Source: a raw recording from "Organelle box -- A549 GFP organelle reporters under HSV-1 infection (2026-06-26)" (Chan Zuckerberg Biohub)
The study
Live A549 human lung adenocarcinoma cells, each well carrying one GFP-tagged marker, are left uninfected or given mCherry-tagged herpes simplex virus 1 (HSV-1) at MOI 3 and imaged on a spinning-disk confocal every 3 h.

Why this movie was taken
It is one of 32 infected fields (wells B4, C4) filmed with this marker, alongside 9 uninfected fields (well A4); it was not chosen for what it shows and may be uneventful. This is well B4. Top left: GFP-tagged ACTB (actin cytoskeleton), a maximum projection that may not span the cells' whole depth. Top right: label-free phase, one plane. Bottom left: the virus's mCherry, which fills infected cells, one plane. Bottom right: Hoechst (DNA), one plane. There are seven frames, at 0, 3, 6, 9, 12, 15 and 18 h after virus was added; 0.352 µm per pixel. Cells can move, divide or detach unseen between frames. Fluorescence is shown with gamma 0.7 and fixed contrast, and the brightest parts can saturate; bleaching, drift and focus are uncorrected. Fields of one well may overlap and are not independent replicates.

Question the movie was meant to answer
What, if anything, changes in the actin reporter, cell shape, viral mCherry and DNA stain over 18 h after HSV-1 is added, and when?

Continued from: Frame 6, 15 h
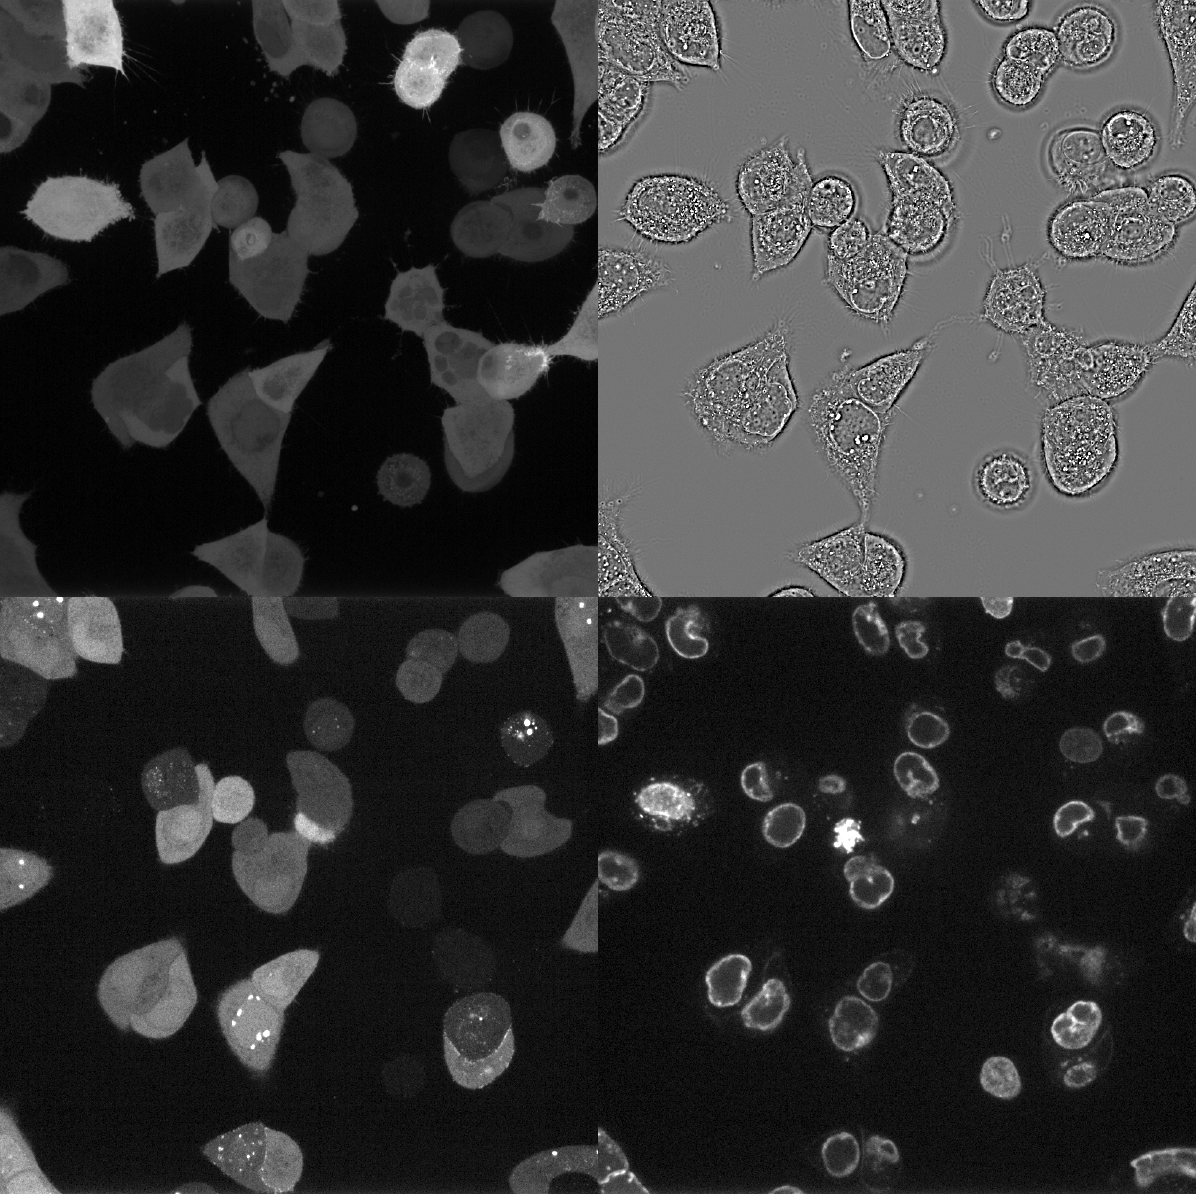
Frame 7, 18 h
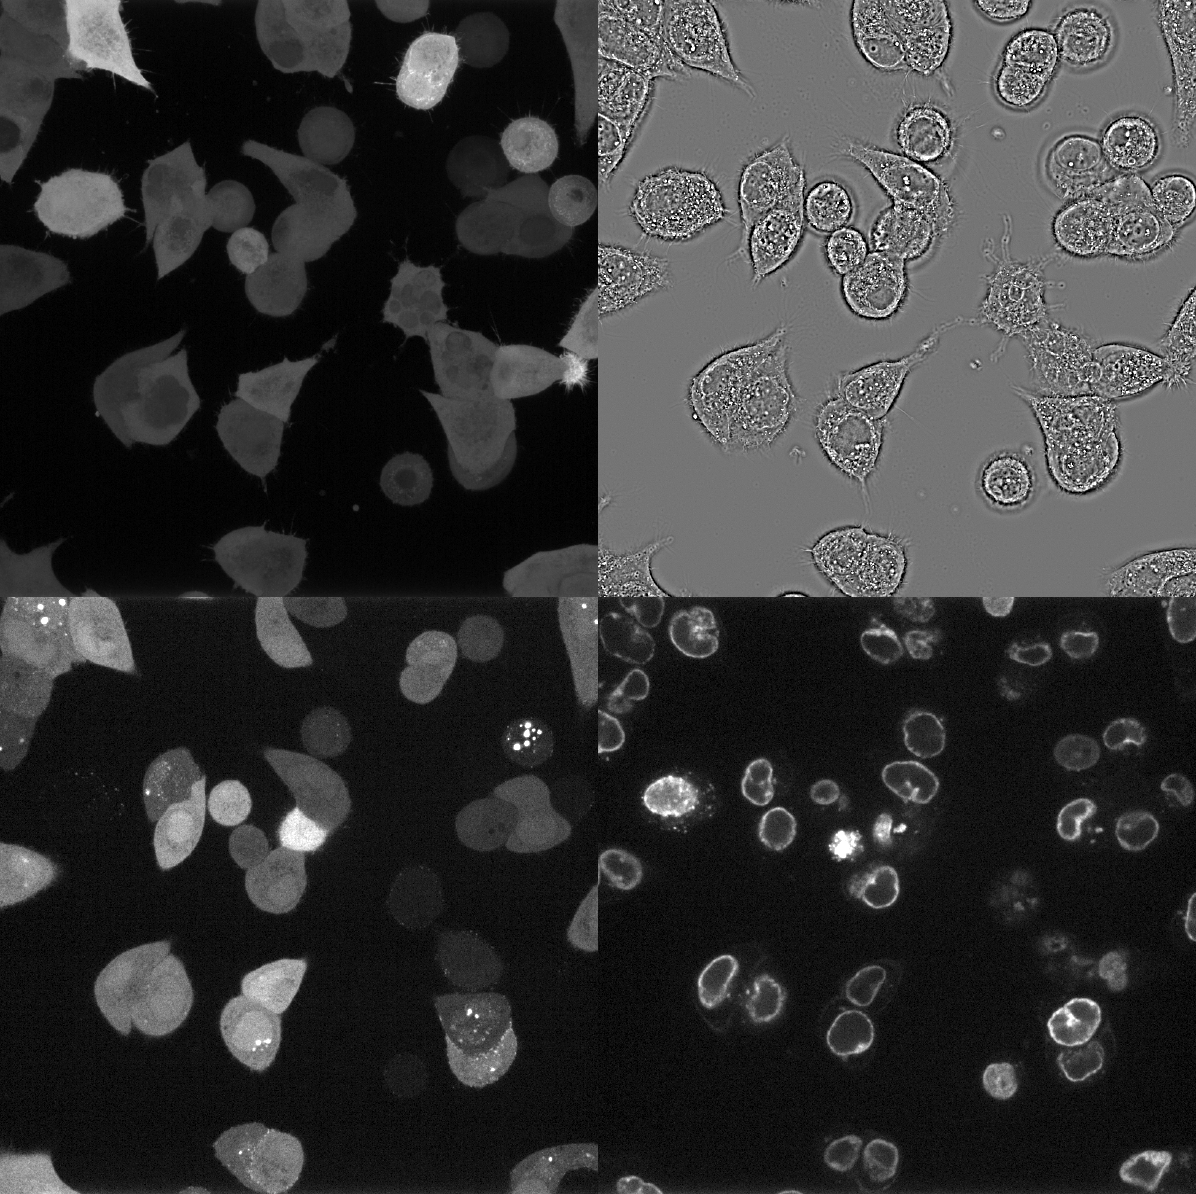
Viral expression is slowing while cell shapes keep diverging: total mCherry rises about 15% since 15 h, after about 45% in the previous 3 h, and the lower-left pair has hardly changed. The upper-edge double ball still gains. The brightest multinucleate cell is again a round body, but its section is only about a quarter of its 9 h area. It has therefore probably contracted, although a neighbour hides part of it, and its DNA is now compact and bright, which could mean late chromatin collapse or death. mCherry still stops sharply at its neighbour.

Adhesion is being remade and lost at once. The central spindle cell withdraws its long tail and the wedge-shaped cell beside the clumped-DNA cell balls up, whereas others extend points. A strongly expressing former ball at the upper edge, mCherry-positive since 9 h, is now pointed and finely spiked, so infected cells still form protrusions. GFP-ACTB has also gathered into one spiky tuft at a cell-cell contact, probably filaments, but the cell bearing it shows almost no viral mCherry, so the tuft says little about actin in late infection.

Large mCherry puncta multiply in one dim ball but decline in the spindle cell, favouring changing vesicles over steady viral accumulation. The early blebbing cell, now rounder, the tuft-bearing cell and a very dim round cell remain near background with filled nuclei, and the isolated ball is weakly positive with its nucleus still filled; most positive cells keep Hoechst rims. General lysis is not seen.

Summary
HSV-1 takes over the nucleus to express and replicate its genome while the host cell's adhesion and chromatin are remodelled. At 0 h, these A549 cells formed a spread island without viral mCherry. By 3 h some had rounded, and by 6 h most had released neighbours and substrate, leaving retraction fibres. mCherry was then plain in four cells. It reached about twenty by 9 h, rose and spread through 15 h, and slowed by 18 h, consistent with staggered first-round infection. Hoechst rims around hollow interiors increased from 6 h and were common by 12 h, as expected if replication compartments displace chromatin (PMC6832731). From 9 h many infected cells regained polygonal or pointed shapes, while a few contracted again. GFP-ACTB stayed mostly diffuse and dimmed modestly, but some positive cells still bore spikes. The actin tuft at 18 h belonged to a cell with almost no mCherry. General lysis was not seen.

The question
The movie largely answers this. Shape changes first, with rounding at 3 h, loss of the island at 6 h and partial respreading from 9 h. Viral mCherry is plain at 6 h, widespread by 9 h and slowing at 18 h. Hoechst-stained DNA moves to nuclear rims from 6 h, most clearly at 12 to 18 h. Three uninfected fields instead stay spread, divide, fill in their gaps and show no mCherry; the two whose nuclei were measured show almost no hollow nuclei. Two other infected fields repeat this movie's sequence. The collapse therefore goes with the inoculated wells, although rounding before mCherry could reflect early viral genes or incoming particles. The actin reporter's field total falls by about 60%, mostly as cells retract; from 9 to 18 h, at constant covered area, it falls about 16%. Near-negative cells dim too, so a viral cause is not shown, and diffuse signal hides filaments. Timing is known only to 3 h.

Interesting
1. Rounding precedes visible mCherry in many cells and then partly reverses (9 to 18 h). It is absent from uninfected wells, so early viral proteins or the inoculum may loosen adhesion temporarily. The sequence is clear, its trigger uncertain. Compare mock and UV-inactivated inocula, imaging adhesion markers every 10 minutes.

2. Three cells keep filled nuclei and near-background mCherry to 18 h: the early blebbing cell, the tuft-bearing cell and a very dim round cell. They may have escaped infection or blocked it early. Two are strong GFP-ACTB expressers, but the third is among the weakest, and across three infected fields GFP-ACTB level did not correlate with mCherry. The pattern is clear, but actin level is an unlikely explanation. Stain for ICP4 and ICP8 to separate uninfected from blocked cells.

3. The spiky multilobed cell, only faintly mCherry-positive, bears long, beaded, phase-visible processes from 12 h, one in a strand reaching toward the nearby spindle cell. Thin retraction fibres radiated from it at 9 h, so remnants that became beaded are a simple explanation; virus-induced projections are another, since US3 kinase drives such outgrowths in the related pseudorabies virus (PMC13431605). I am unsure which, and clear elongation is not shown. Test with faster imaging, tubulin and actin labels, and a US3-deleted virus.

